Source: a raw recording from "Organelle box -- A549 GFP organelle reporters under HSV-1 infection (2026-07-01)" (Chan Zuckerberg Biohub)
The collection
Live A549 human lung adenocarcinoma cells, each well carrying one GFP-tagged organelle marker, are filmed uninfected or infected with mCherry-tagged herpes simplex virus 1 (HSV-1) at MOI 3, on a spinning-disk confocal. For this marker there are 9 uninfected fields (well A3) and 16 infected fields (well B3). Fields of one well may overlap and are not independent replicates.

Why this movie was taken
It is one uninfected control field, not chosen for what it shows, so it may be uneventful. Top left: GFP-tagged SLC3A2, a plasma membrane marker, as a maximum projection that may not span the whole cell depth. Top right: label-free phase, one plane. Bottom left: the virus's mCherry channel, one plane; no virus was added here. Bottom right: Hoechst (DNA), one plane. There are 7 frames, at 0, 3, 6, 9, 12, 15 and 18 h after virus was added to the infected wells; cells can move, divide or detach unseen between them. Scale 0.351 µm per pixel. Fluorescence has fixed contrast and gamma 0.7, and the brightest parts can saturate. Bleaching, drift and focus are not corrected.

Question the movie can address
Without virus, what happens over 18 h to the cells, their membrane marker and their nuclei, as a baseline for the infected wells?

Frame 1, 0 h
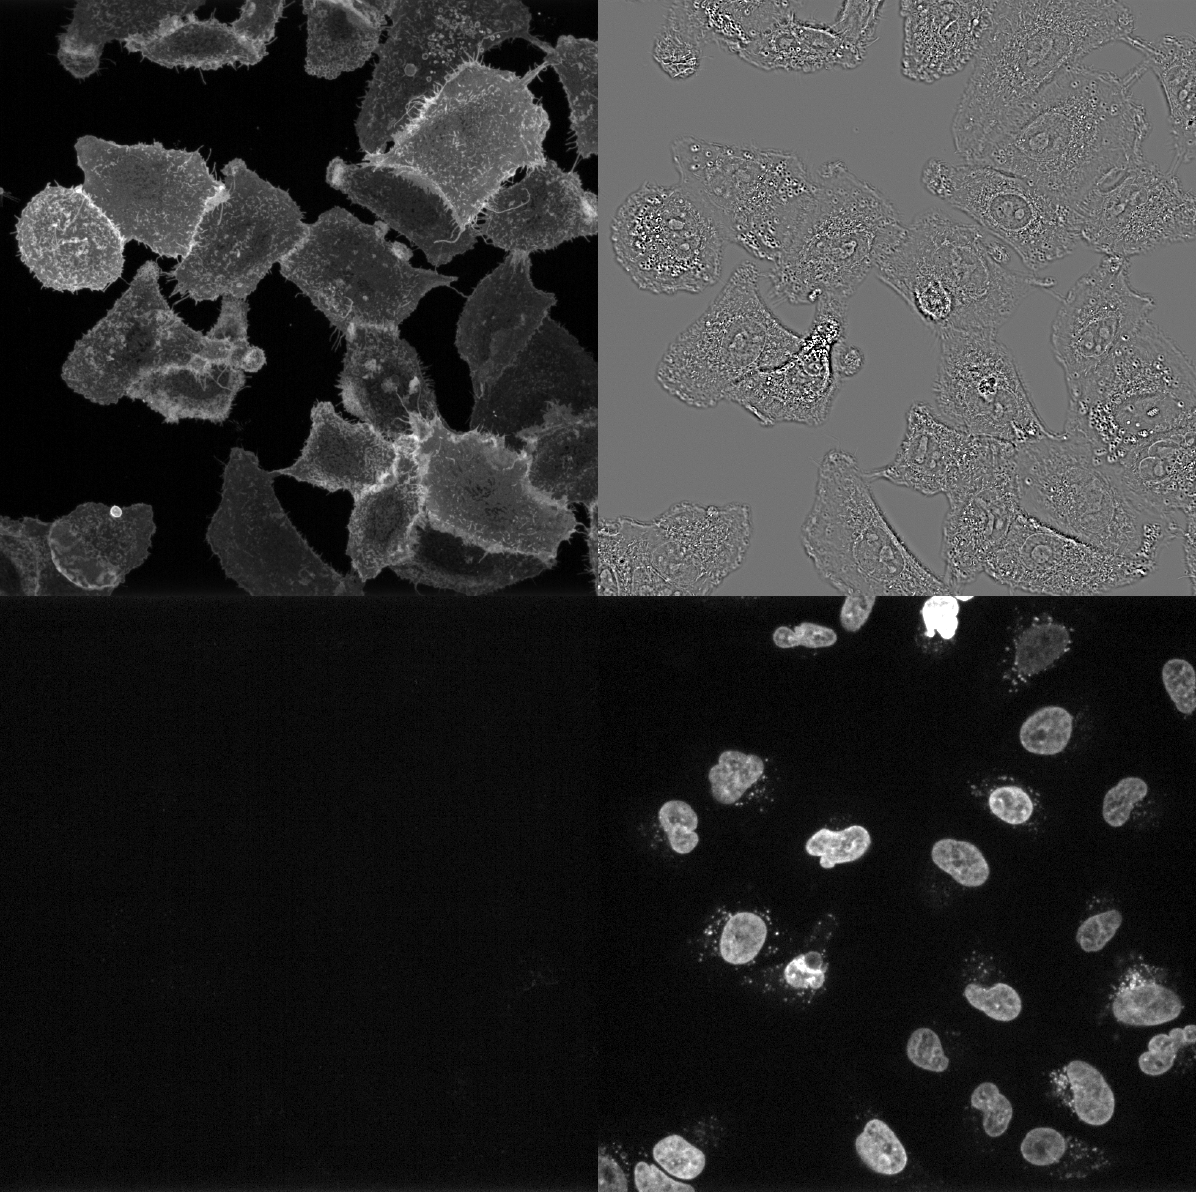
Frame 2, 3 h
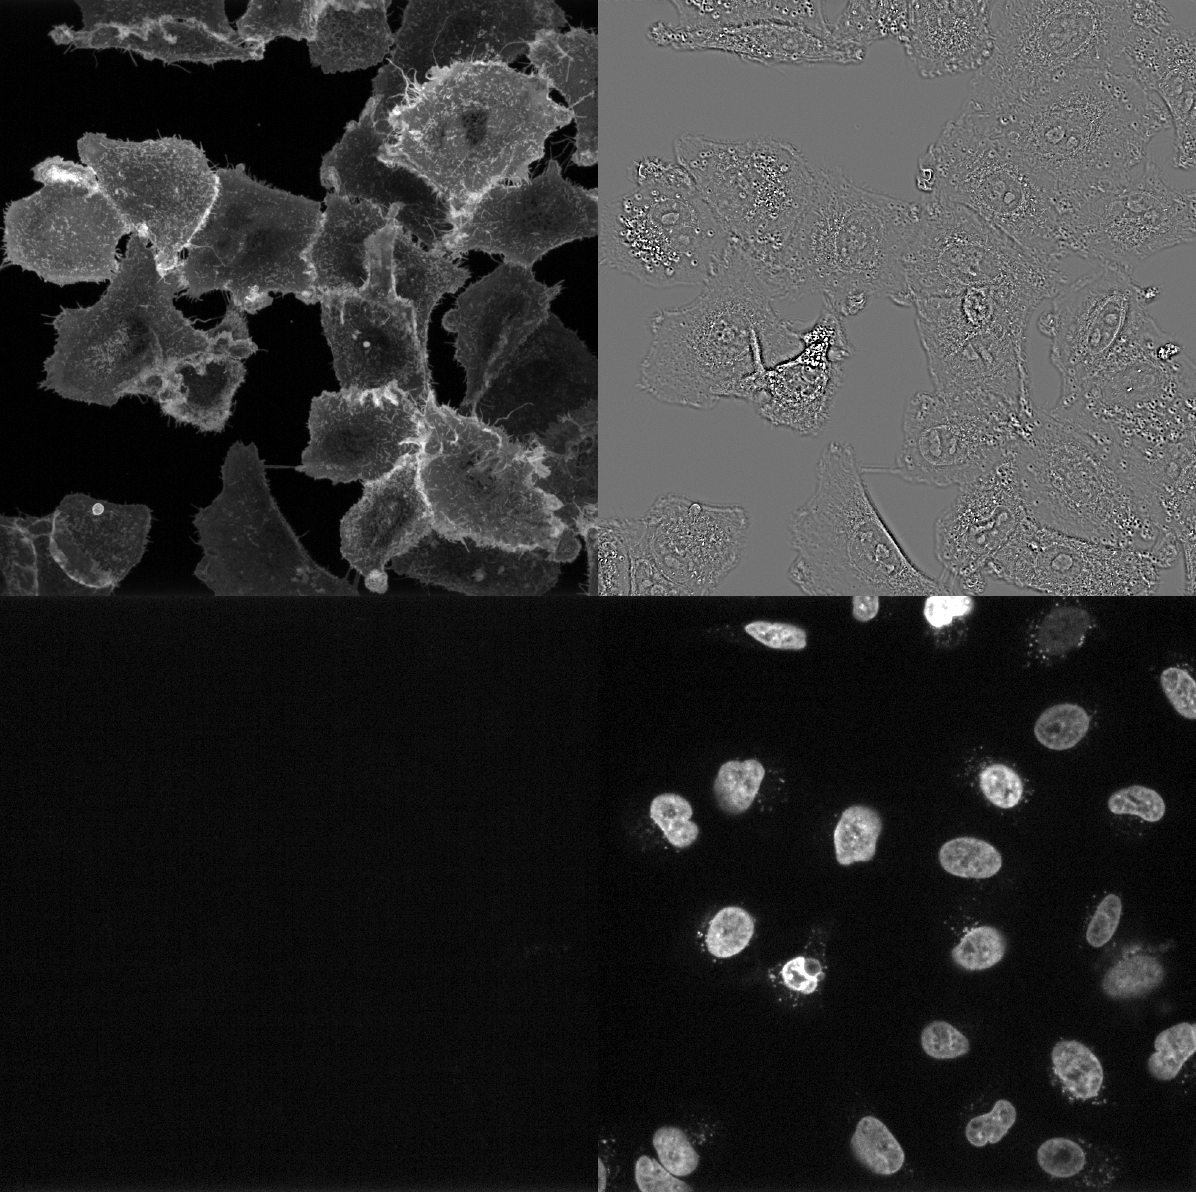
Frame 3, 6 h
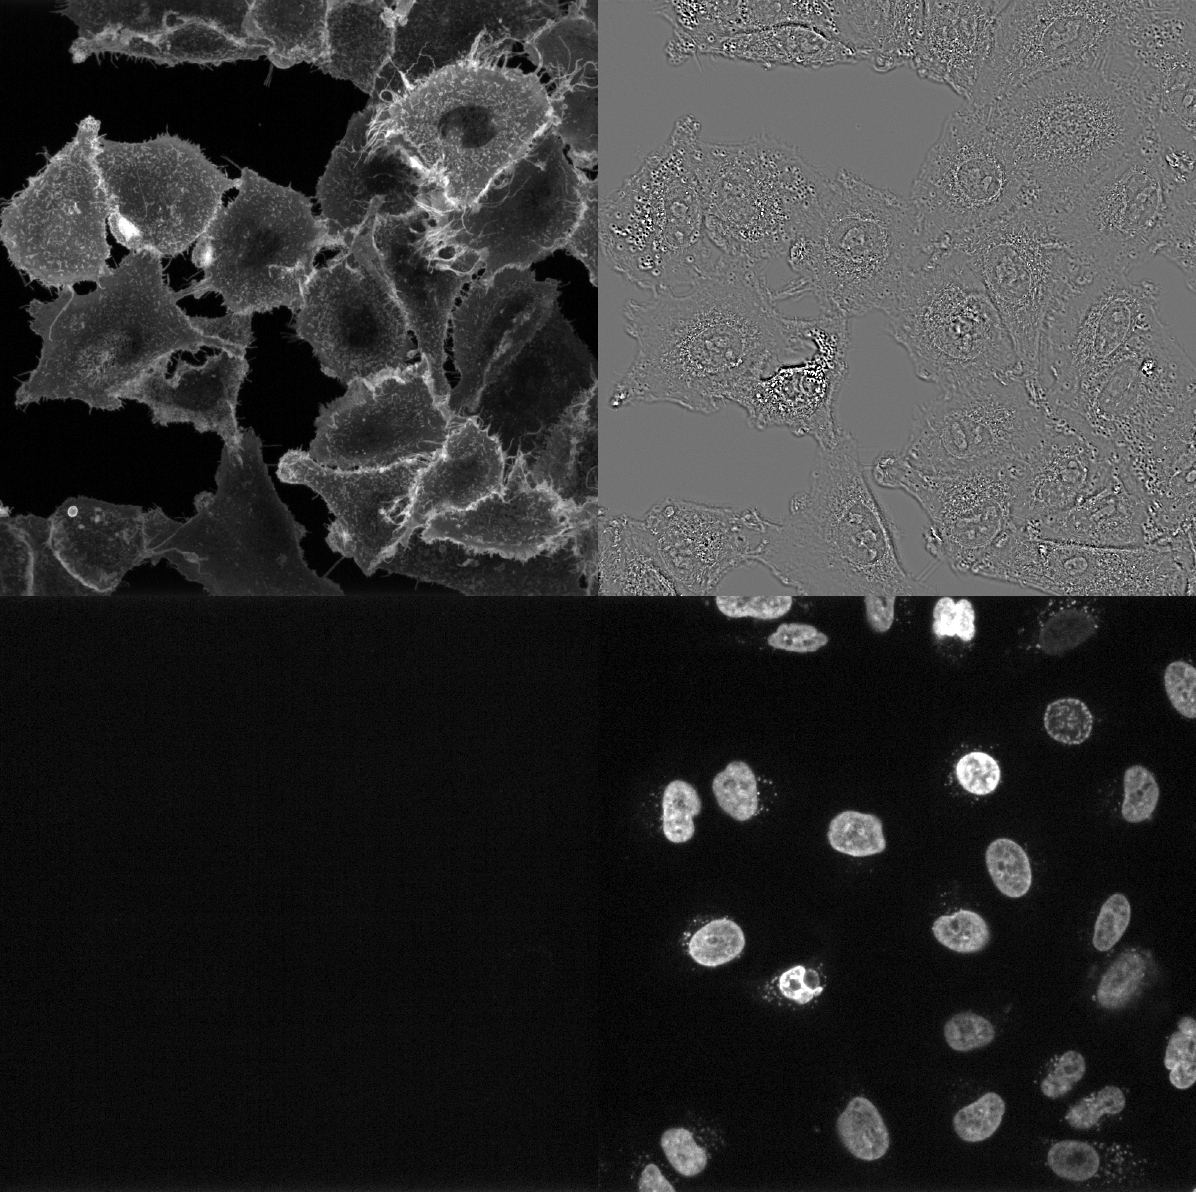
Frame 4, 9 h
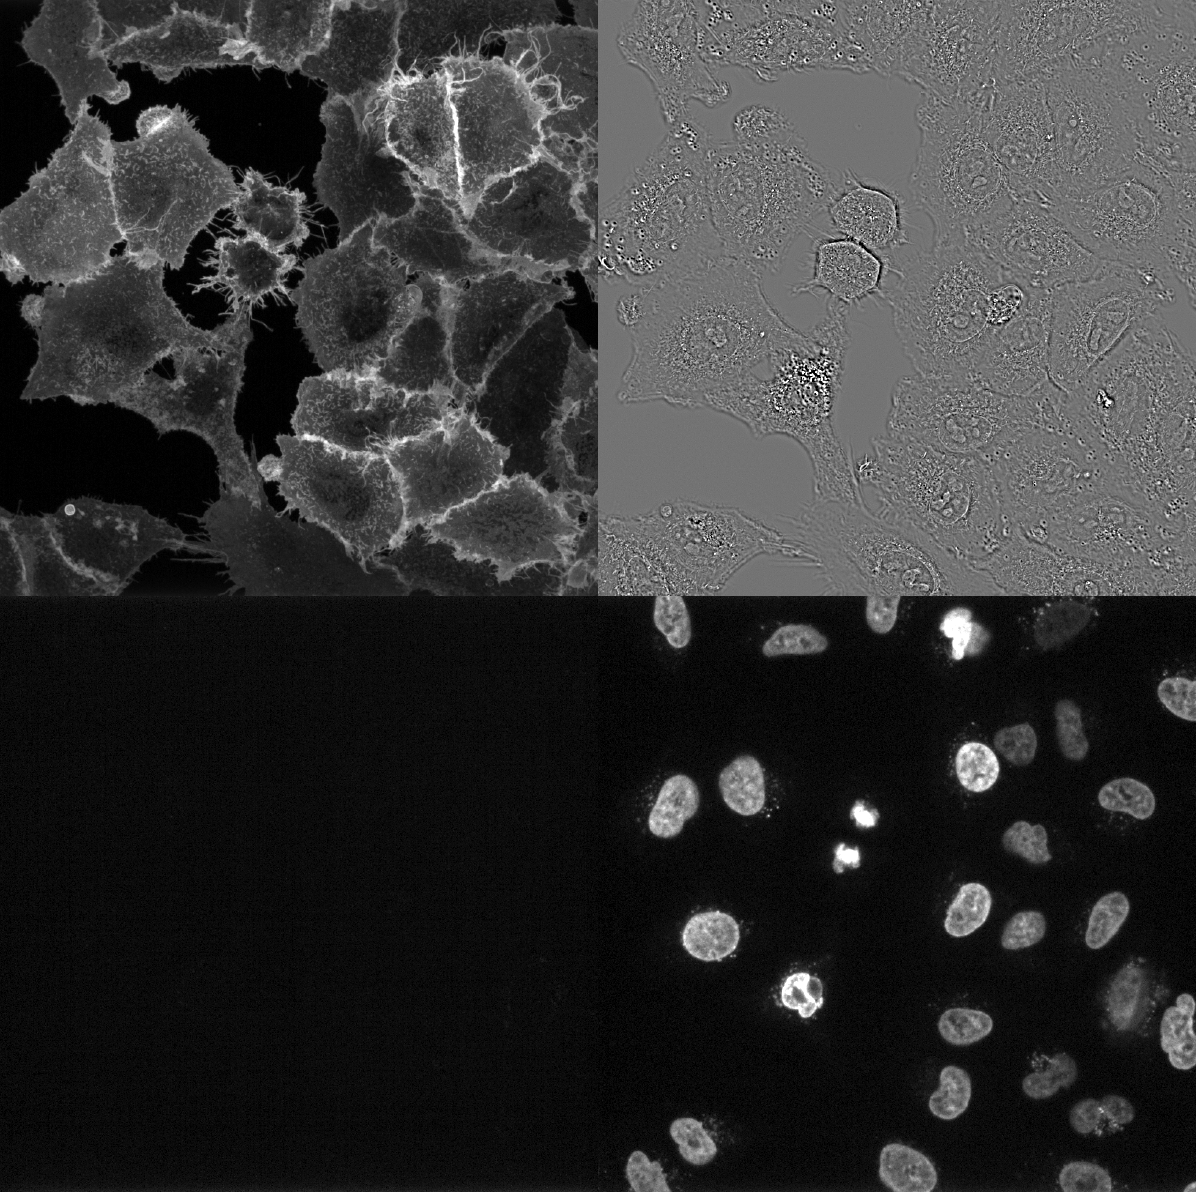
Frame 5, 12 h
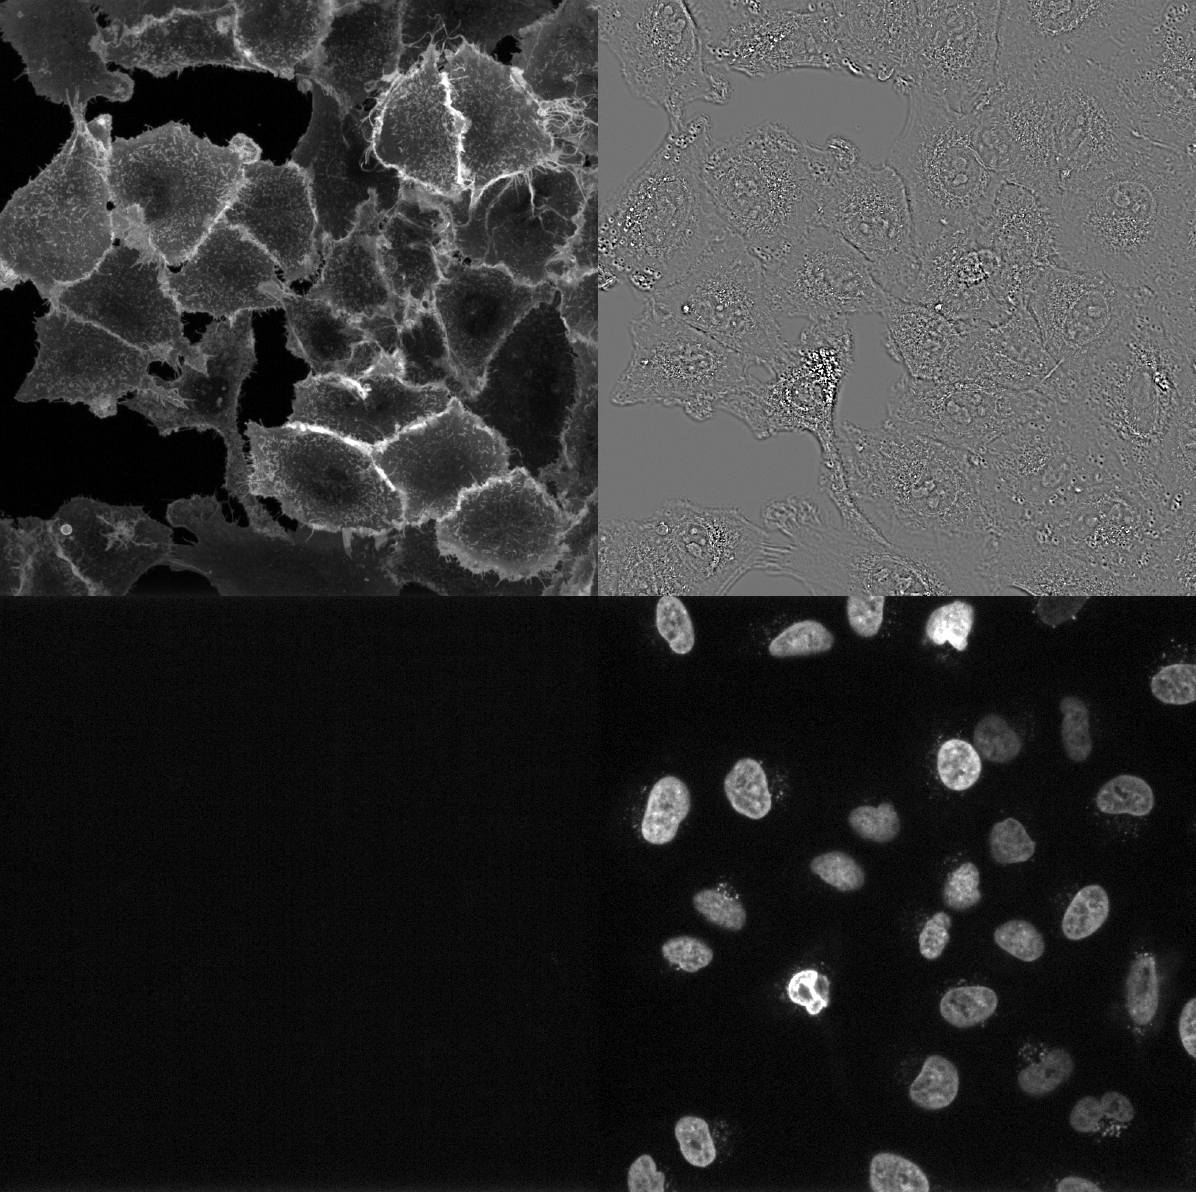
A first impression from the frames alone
A condensed, gapped nucleus stays stable for 18 h in a living, shape-changing cell. Seen: the compact bright chromatin, the pale round compartment and an internal gap (clear from 3 h) persist while the cell extends a process, contracts and relaxes, and it never divides while its neighbours do. Known: apoptosis usually fragments a nucleus and detaches the cell within hours. Inference: this looks like stable stress, arrest or senescence, or a ring-like or deeply invaginated nucleus, rather than dying. It is a useful warning, because condensed chromatin with a pale compartment could be misread as viral damage in the infected wells.

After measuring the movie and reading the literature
Odd lobed nucleus persists in a living cell
In an uninfected well, one grainy, moving lung cancer cell keeps an unusually bright nucleus with a pale round compartment for 18 hours without visibly dividing or dying; the nucleus is normal in size and slowly changes shape, and what the pale compartment is cannot be settled from these images.

What cannot be tested comes first: one Hoechst plane without lamin cannot identify the pale compartment, and no marker here reports arrest, senescence or caspase activity. Two checks went against my first reading. The compartment's core has only 0.17-0.25 of the bright body's signal, below the half reported for blebs, and it exceeds the 95th percentile of nearby blur in only 2 of 7 frames. The central gap is no brighter in phase than random patches of the same nucleus.

What is seen: one cell, in 7 of 7 frames, carries a bright nucleus with a pale round compartment on its right edge, a small dark gap, and a lower-right bud that grows into a lobe. The cell stays attached, contracts, later extends a process, and does not visibly divide, while three mitotic events occur in the field.

Two words in the first reading need correcting. 'Condensed' holds for brightness only: area is 171-219 µm², against field medians of 187-235 µm². 'Stable' holds for the arrangement only: the lobes remodel, and slice signal rises 47%. That rise is ordinary, since 3 of 4 other non-dividing nuclei rise by 42-74%. Not dividing in 18 h is ordinary here for the same reason.

The leading explanation is a dysmorphic nucleus with a chromatin-poor lobe (about 45%). It rests on the compartment's own Hoechst rim in 7 of 7 frames and the absence of a membrane ring. A vacuole or invagination wrapped by a thin nuclear shell is close behind (about 33%). The gap may be a nucleolus, being smoother than most of the nucleus in 5 of 7 frames, but this is inference. Death within the movie is not seen. Stress or senescence is possible: the cell is twice as granular as typical in every frame.

An equivalent is present in 0 of 3 other fields of this well, so nothing can be said about A549 cells in general. The warning about viral damage is fair in a narrow form. In 2 of 2 infected fields, 23 of 23 pale-centred detections from 9 h were mCherry-positive and dimmer than this nucleus. Before 9 h neither mCherry nor brightness separates them reliably.

The raw data could affect this: gamma 0.7, saturation and a single slice distort brightness and could blur DNA into the compartment. Projection applies only to the GFP, and could hide a faint ring. None of these creates a persistent rimmed shape. Excerpting to 3-hour frames could hide brief events.

Nearest known is PMC13761373, on long-lived nuclear blebs. What remains new is a single unverified A549 example.

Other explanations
1. Vacuole, lipid body or cytoplasmic invagination pressing into or overlapping the nucleus: about 33%. For: smooth round outline with its own phase boundary at several times, very low core, blur not excluded, main body curves around it, granular cytoplasm. Against: complete outer Hoechst rim, which would need a thin nuclear shell around it. 
2. Micronucleus or second pale nucleus abutting: about 12%. For: its median density resembles ordinary nuclei. Against: 5-6 µm and never separates. 
3. Cell-in-cell: about 4%. Against: no SLC3A2-GFP ring in 7 of 7; projection contrast limits this. 
4. Two overlapping ordinary nuclei: about 3%. Against: parts move as one; overlap would brighten. 
5. Pure display artefact: under 2%. The remaining 1-2% is unassigned.
Separate question, state of the cell: stressed, arrested or senescent, about 40%. For: granular in 7 of 7 frames, over-bright chromatin. Against: no marker, nucleus not enlarged, and at least three clean neighbours also did not divide in 18 h. Slow death: about 7%. For: brightness, saturation and granularity. Against: no shrinkage, fragmentation or detachment by 18 h; filming ends there.

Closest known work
Nearest: PMC13761373 (opened, passages read): time-lapse of nuclear blebs, many lasting until mitosis; HT1080 mean lifetime 13.1 ± 1.3 h. Same, if this is a bleb: a persistent lobe on a live interphase nucleus. Differs: MEF/HT1080 with NLS-GFP; rupture tracked. Left as new: only one A549 example of at least 18 h, compartment unverified. 
PMC11883270 (opened, passages read): bleb DNA density about half the body, also live with Hoechst. Same: reduced density. Differs: the core here is 0.17-0.25 of the body, a poorer match; lamin was checked there. 
PMC8774169 (opened, passages read): distorted, blebbed nuclei in radiation-senescent WI-38. Differs: induced, enlarged, marker-verified. 
PMC5378911 (opened, passages read): HSV-1 marginalises host chromatin. Differs: infected. 
PMC3206950 and PMC5268651 (abstracts only): interphase nuclear budding; detection of blebbed nuclei.

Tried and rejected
Pyknosis: area normal and not shrinking. Cell-in-cell: no GFP ring. Special Hoechst gain: rejected, 3 of 4 non-dividing neighbours gain as much or nearly so. Phase brightness as proof of a nucleolus: a check looked supportive (same offset as A5 nucleoli), but the random-patch null did not support it. DNA density as proof of a bleb: weakened by the blur control. Brightness as a separator from infection: works only from 9 h; at 0-6 h infected wells contain nuclei as bright as the target (0.49-0.79). Dark-compartment detector: finds the target 7 of 7 times but also nucleoli and merged nuclei, so it gives no rate. Searches 13, 24 and 29 gave no closer match.

